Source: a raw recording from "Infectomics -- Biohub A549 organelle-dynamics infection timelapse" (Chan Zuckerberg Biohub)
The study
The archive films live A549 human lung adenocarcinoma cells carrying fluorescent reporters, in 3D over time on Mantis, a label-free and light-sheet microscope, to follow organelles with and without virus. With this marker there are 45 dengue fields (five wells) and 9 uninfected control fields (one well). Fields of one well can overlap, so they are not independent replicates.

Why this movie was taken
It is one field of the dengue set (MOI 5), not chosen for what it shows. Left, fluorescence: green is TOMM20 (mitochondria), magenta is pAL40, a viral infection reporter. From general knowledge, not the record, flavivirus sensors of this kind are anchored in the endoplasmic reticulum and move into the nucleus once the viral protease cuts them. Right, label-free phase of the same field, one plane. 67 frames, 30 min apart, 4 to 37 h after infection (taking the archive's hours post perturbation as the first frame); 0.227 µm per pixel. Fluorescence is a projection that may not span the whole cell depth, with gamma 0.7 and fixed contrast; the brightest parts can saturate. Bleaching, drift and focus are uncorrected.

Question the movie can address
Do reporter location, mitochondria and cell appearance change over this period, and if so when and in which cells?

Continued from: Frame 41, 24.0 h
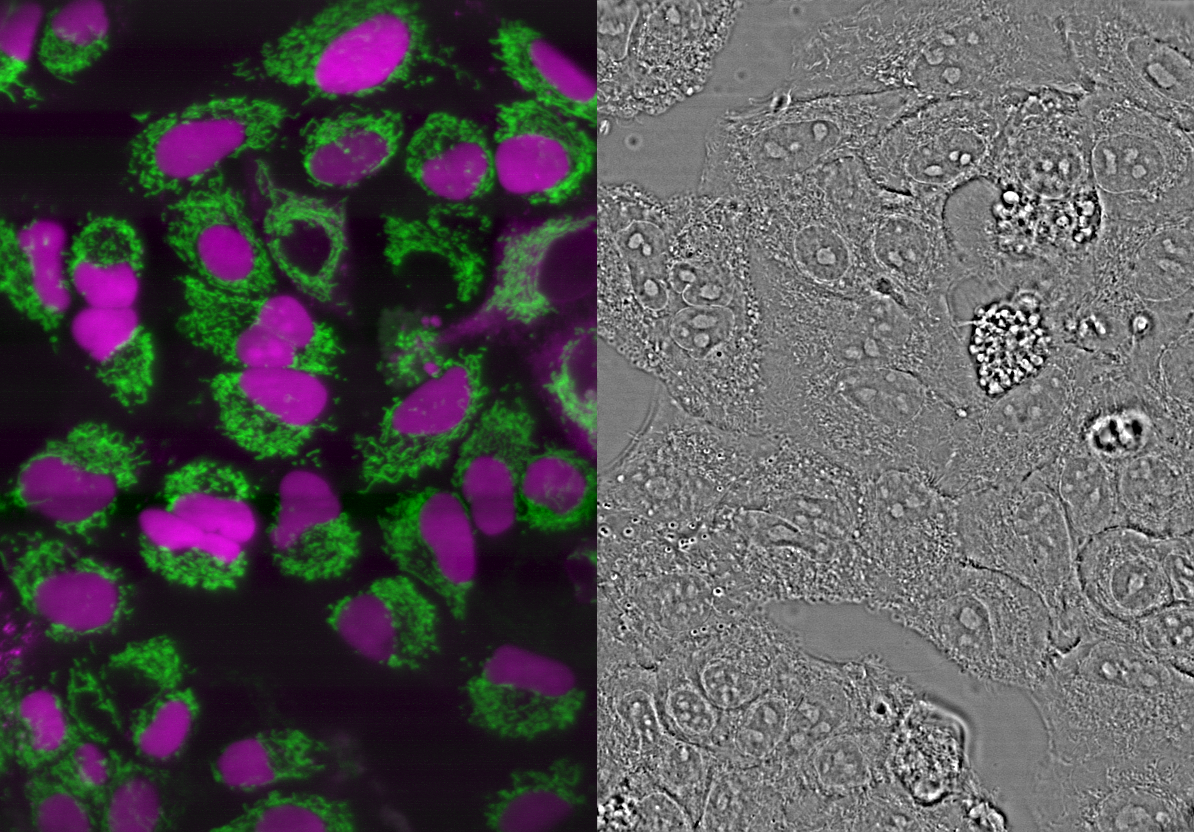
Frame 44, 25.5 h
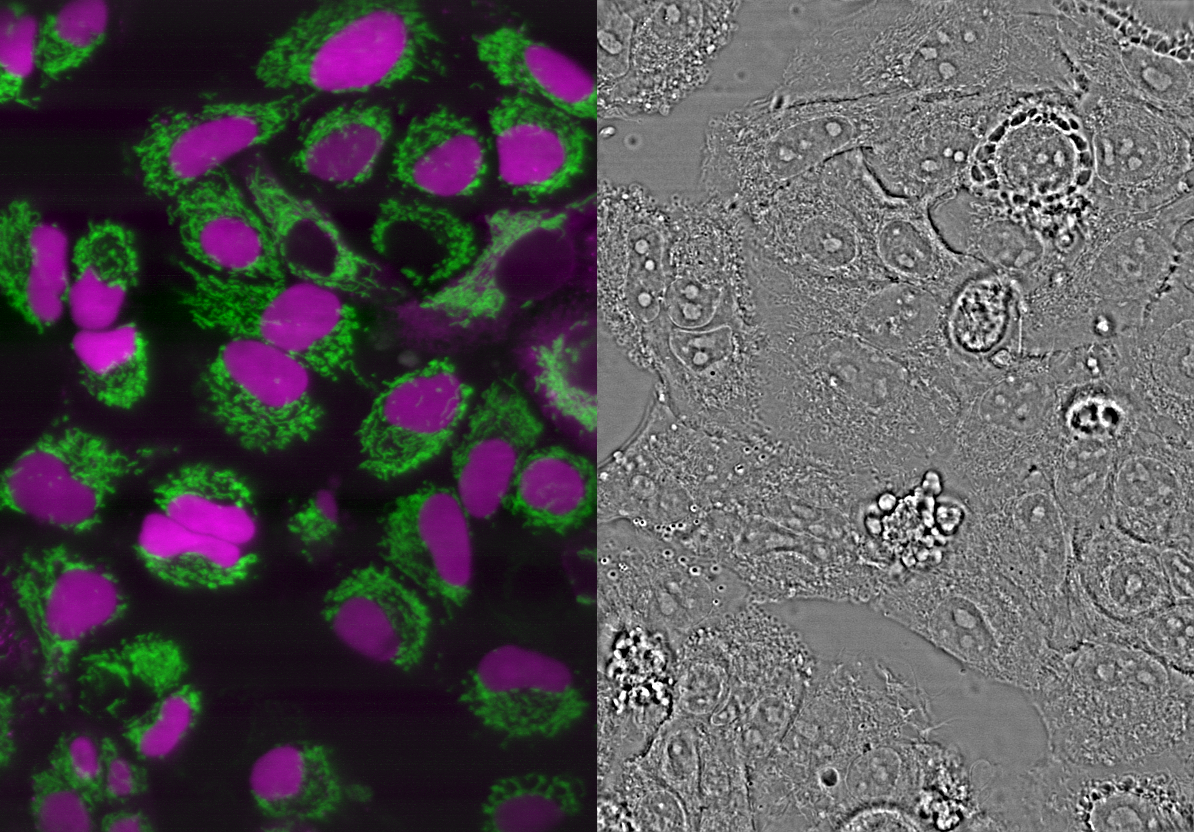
Cell death continues, but still only in scattered cells. A cell between the brightest daughter pair and the lower gap is flat with a filled nucleus at 25.0 h. By 25.5 h it is a blebbing body with clumped mitochondria and a small, weaker pAL40 remnant, which fits abrupt apoptotic contraction better than mitotic rounding. At the lower left, a filled nucleus has been lost since 24.0 h as a rough body forms nearby, probably another death. The earlier apoptotic cell has lost nearly all fluorescence, through leakage or lifting out of the imaged depth.

The surviving dark-nucleus cell closes its mitochondrial arch into a ring and stays flat, while the blebbed remains of its reporter-free neighbour persist beside it. Its right-hand neighbour spreads a pAL40-rich process into the vacated ground.

Two cells gain beaded, vesicle-like borders yet keep filled nuclei and mitochondria, perhaps from edge retraction or vacuoles. The creased central nucleus smooths into one oval, supporting reversible indentation. Both cells lost in this interval had filled nuclei, but so do most cells, and the brightest nuclei survive, so the amount of nuclear pAL40 does not by itself predict death.

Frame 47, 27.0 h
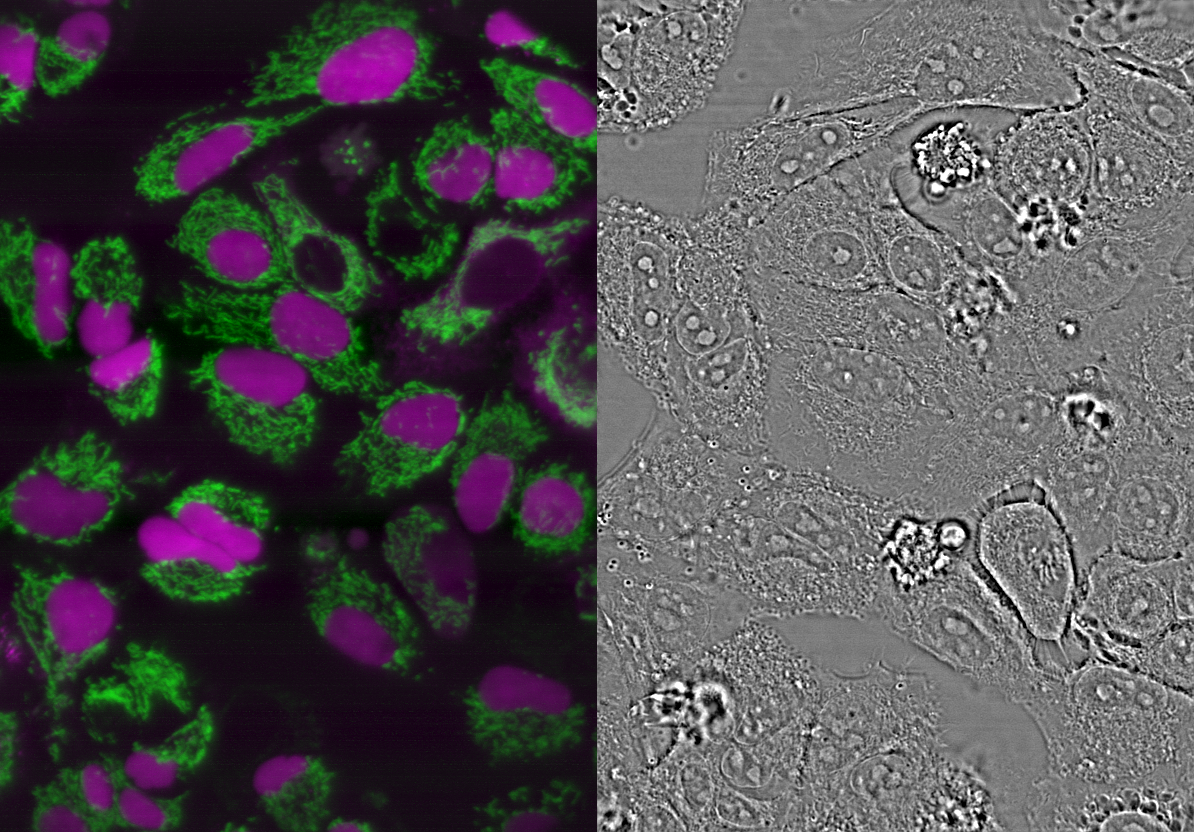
Sporadic cell death and division now proceed side by side. Next to the cell with the beaded border, a neighbour still has a filled nucleus and a ring of mitochondria at 26.0 h; by 26.5 h it is a blebbing body with scattered TOMM20 puncta and almost no pAL40. This fits apoptotic contraction with reporter leakage, and its withdrawal leaves a gap edged by taut neighbours. The beaded cell itself smooths its border by 27.0 h while keeping nuclear pAL40 and networked mitochondria, so vacuolation or edge retraction there was reversible, not an early step of death.

To the right of the earlier apoptotic body, a cell that was flat with a filled nucleus at 26.5 h retracts by 27.0 h but stays anchored at its corners. Its pAL40 dims sharply, its mitochondria break up, and phase shows dark streaks, probably condensed chromosomes. Mitotic entry with envelope breakdown is therefore likelier than death, pending daughters.

The brightest nuclei survive and the dark ones stay dark. Most cells lost so far had filled nuclei, as most cells here do, so infection could contribute to death without the reporter level setting which cell goes next.

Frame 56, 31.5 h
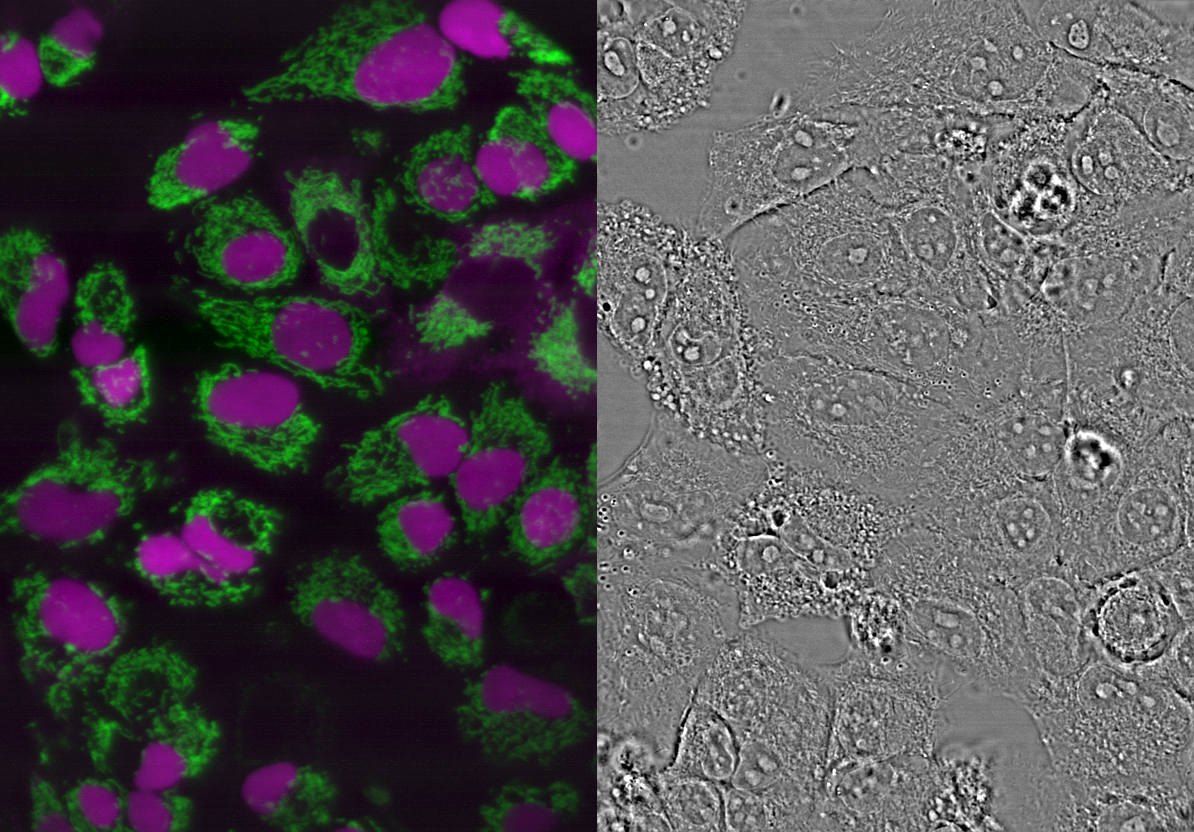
The layer is repairing itself and still cycling, with little new death. The cell that was retracting at 27.0 h was in mitosis: by 28.0 h two daughters occupy its site, and their pAL40-filled nuclei and mitochondrial networks persist as they spread. Neighbours spread into the upper gap and the taut edge largely disappears, while the apoptotic bodies persist or shrink with almost no TOMM20 or pAL40 left, as expected for permeabilised remnants. At the lower right a nearly reporter-free cell gradually rounds, so its fate, division or death, cannot be read from pAL40.

The brightest apposed pair becomes granular and vesicle-rich by 31.5 h; one nucleus narrows into an angular shape beside a dark space ringed by mitochondria, perhaps a vacuole indenting it. The left-edge cells also gain vesicles, but the bright upper-edge cell does not, so virus-induced vacuolation is only a guess.

The cell with cytoplasmic pAL40 and a dark nucleus gradually parts its mitochondria into two caps flanking the nucleus, still without nuclear filling.

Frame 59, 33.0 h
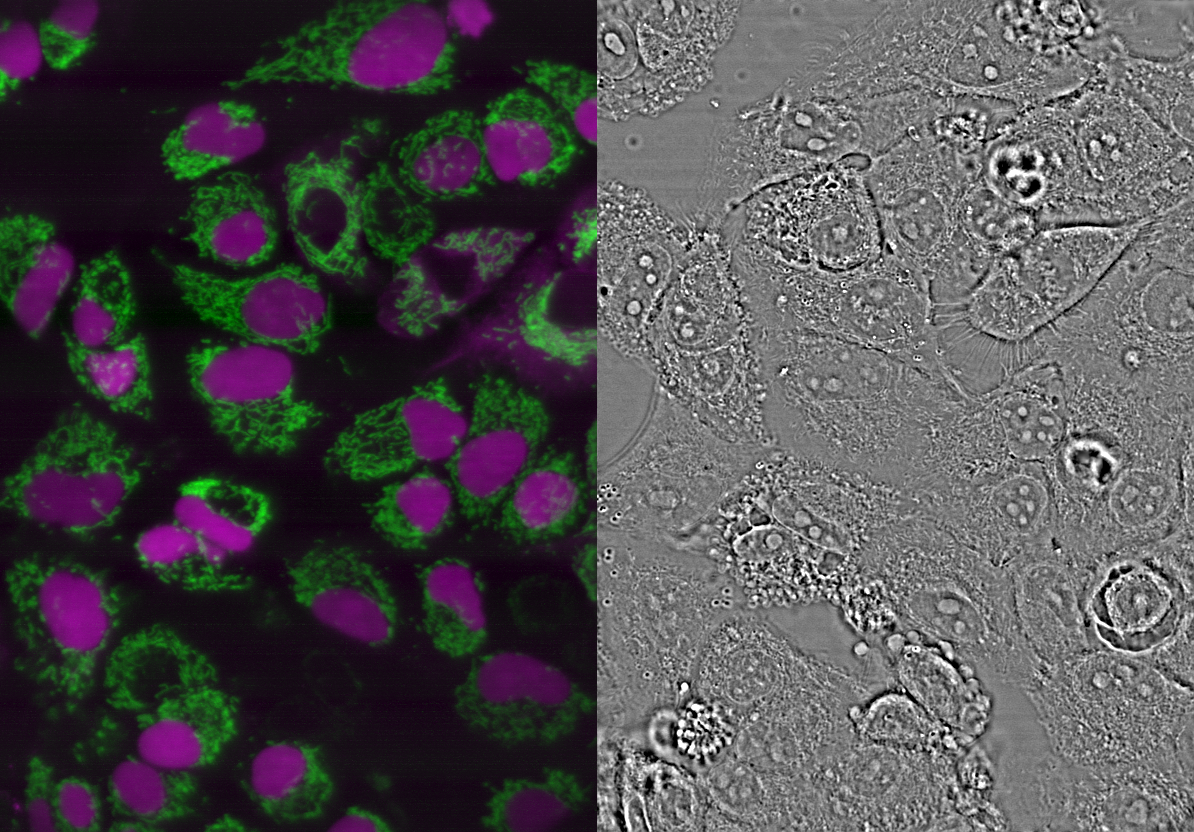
A strongly pAL40-positive cell now appears to die, so strong nuclear reporter does not protect a cell. Beside the upper-edge cell, this neighbour stays flat through 32.5 h; by 33.0 h it has become a rough, blebby body with a small, irregular, still bright nucleus, and its mitochondria are gone from view. This fits apoptotic condensation. No such collapse was seen in uninfected fields over these hours, so infection is a likely contributor, though nothing here reports why this cell dies now.

Below the left part of that sheet, a cell with a filled nucleus turns granular and draws in its border over about an hour. It keeps its nuclear pAL40 and mitochondrial ring, which favours stress or early collapse over mitosis. The cytoplasmic-pAL40 cell also retracts, leaving fibres, but its mitochondria have spread as short pieces and its nuclear outline has become irregular, so it is probably entering mitosis; pAL40 stays outside the dark nuclear region.

In the lower gap, an almost unlabelled cell rounds with a probable metaphase plate at 32.0 h and gives two blebbing bodies by 33.0 h, probably daughters. The rounded lower-right cell stays unsplit, making ordinary mitosis unlikely. The mitochondria-ringed vacuole still flattens its bright nucleus.

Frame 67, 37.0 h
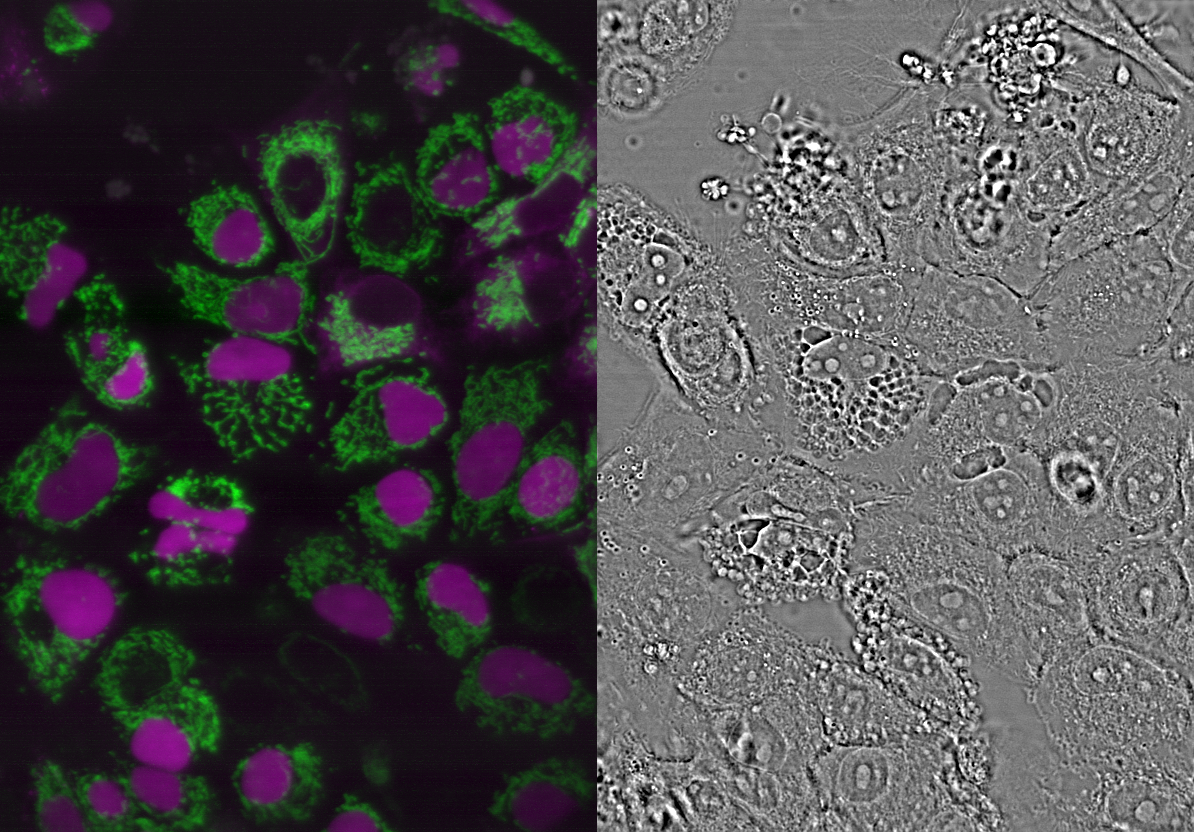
Vacuolation and death now come to the fore in cells with nuclear pAL40. From about 34.5 h, a flat central cell fills with large vacuoles until its cytoplasm is a honeycomb. Its mitochondria become strands threaded between them, while the nucleus stays filled, flattened against one side. A left-edge cell and the brightest apposed pair vacuolate too, and the pair's nuclei are squeezed into angular shapes. Swollen endosomes or ER are likely; macropinosomes are an alternative. A dengue field from another well shows similar honeycombed cells and two uninfected fields do not, so light stress alone is unlikely.

Three filled-nucleus cells along the upper edge are lost, probably apoptotic: one by 34.0 h, leaving pAL40 fragments, one by 35.0 h, and the long-bright cell between 36.0 and 36.5 h. Two leave blebbing bodies.

The retracting cytoplasmic-pAL40 cell has divided by 33.5 h, and its right-hand neighbour rounds at 34.0 h and divides by 35.0 h. Their daughters keep dark nuclei, in one case about a third as bright at 37 h as the reporter over its mitochondria, so mitosis does not release this reporter. The rounded lower-right cell re-spreads without visible division. Uninfected fields keep nuclei this dark throughout, so the filled nuclei here very probably report NS2B-NS3 activity, and these few dark cells little or none.

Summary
Dengue makes its proteins at the ER, where NS2B-NS3 protease would release an ER-anchored sensor to the nucleus. At 4 h, pAL40 is mainly cytoplasmic and punctate. The first nuclei stand well above their surroundings at about 9 h; about 10 do by 11 h, 17 by 12.5 h and 24 by 14 h, followed by a plateau of 26 to 30, while a few stay dark. Three uninfected fields show at most two such nuclei at any time checked, and a dengue field from another well follows the same course. The cells keep cycling after filling. In mitosis, mitochondria fragment and nuclear pAL40 disperses as the envelope presumably opens; daughters re-concentrate it within about 30 to 60 minutes and rebuild networks. Cells with cytoplasmic pAL40 and dark nuclei divide without filling them (33.5 to 37 h), so division alone does not release the reporter.

Scattered cells collapse and bleb from about 22 h, probably by apoptosis, and neighbours spread into some gaps. Nearly all had filled nuclei, as most cells do; one, at 24 h, had almost no reporter. From 33 to 36.5 h several filled-nucleus cells along the upper edge are lost. From 31.5 h, some filled-nucleus cells become vesicle-rich, and by 37 h one is a honeycomb of vacuoles. Mitochondria elsewhere remain largely networked.

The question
Largely answered. Reporter location changes in most cells between about 9 and 14 h: compare 4.0, 9.5 and 16.0 h. A similar sensor in other dengue-infected cells starts to move at about 8 h and reaches half its maximum at about 14 h, with no rise in uninfected cells (PMC9640912). With the uninfected fields here, this makes NS2B-NS3 activity the likeliest cause. The reporter-negative cell cannot report, and some cells keep cytoplasmic reporter beside a dark nucleus through 37 h. Mitochondria change mainly during mitosis (9.5, 16.0 h), death (24.0 h) or vacuolation (37.0 h); no general fragmentation follows nuclear filling. Appearance changes late, with blebbing deaths from 22 to 24 h and strong vacuolation from about 34.5 h, in a minority of cells. Neither was seen in two uninfected fields from 20 to 37 h, so both probably follow infection. But those fields come from one well, and since most cells are filled, the movie cannot show why particular cells die. Independent infection staining is still needed.

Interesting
1. Vacuolation appears in cells with filled nuclei, with mitochondria threaded between vacuoles (37 h), and honeycombed cells also appear in a second dengue well. Swollen ER, endosomes or macropinosomes could explain it. I am confident of the vacuoles and fairly confident of the link to infected wells, not of the mechanism. ER and endosome markers, dextran uptake and NS3 staining would test it.

2. Cells with cytoplasmic pAL40 and dark nuclei look like uninfected cells and divide without nuclear filling, while filled neighbours pass on a nuclear pool. Perhaps the former escaped infection or suppress replication. The lasting difference is fairly secure, its cause is not. Lineage tracking followed by viral RNA and interferon-response staining, plus a cleavage-site mutant reporter, would separate infection from expression.

3. The brightest apposed daughters keep lobed, deformed nuclei for many hours after division, and vacuoles squeeze them later. Centrosomal or cytoskeletal indentation, crowding or missegregation could contribute. The shape is clear, the mechanism a guess. DNA, lamin and centrosome imaging, with acute microtubule or actomyosin inhibition, could distinguish these.

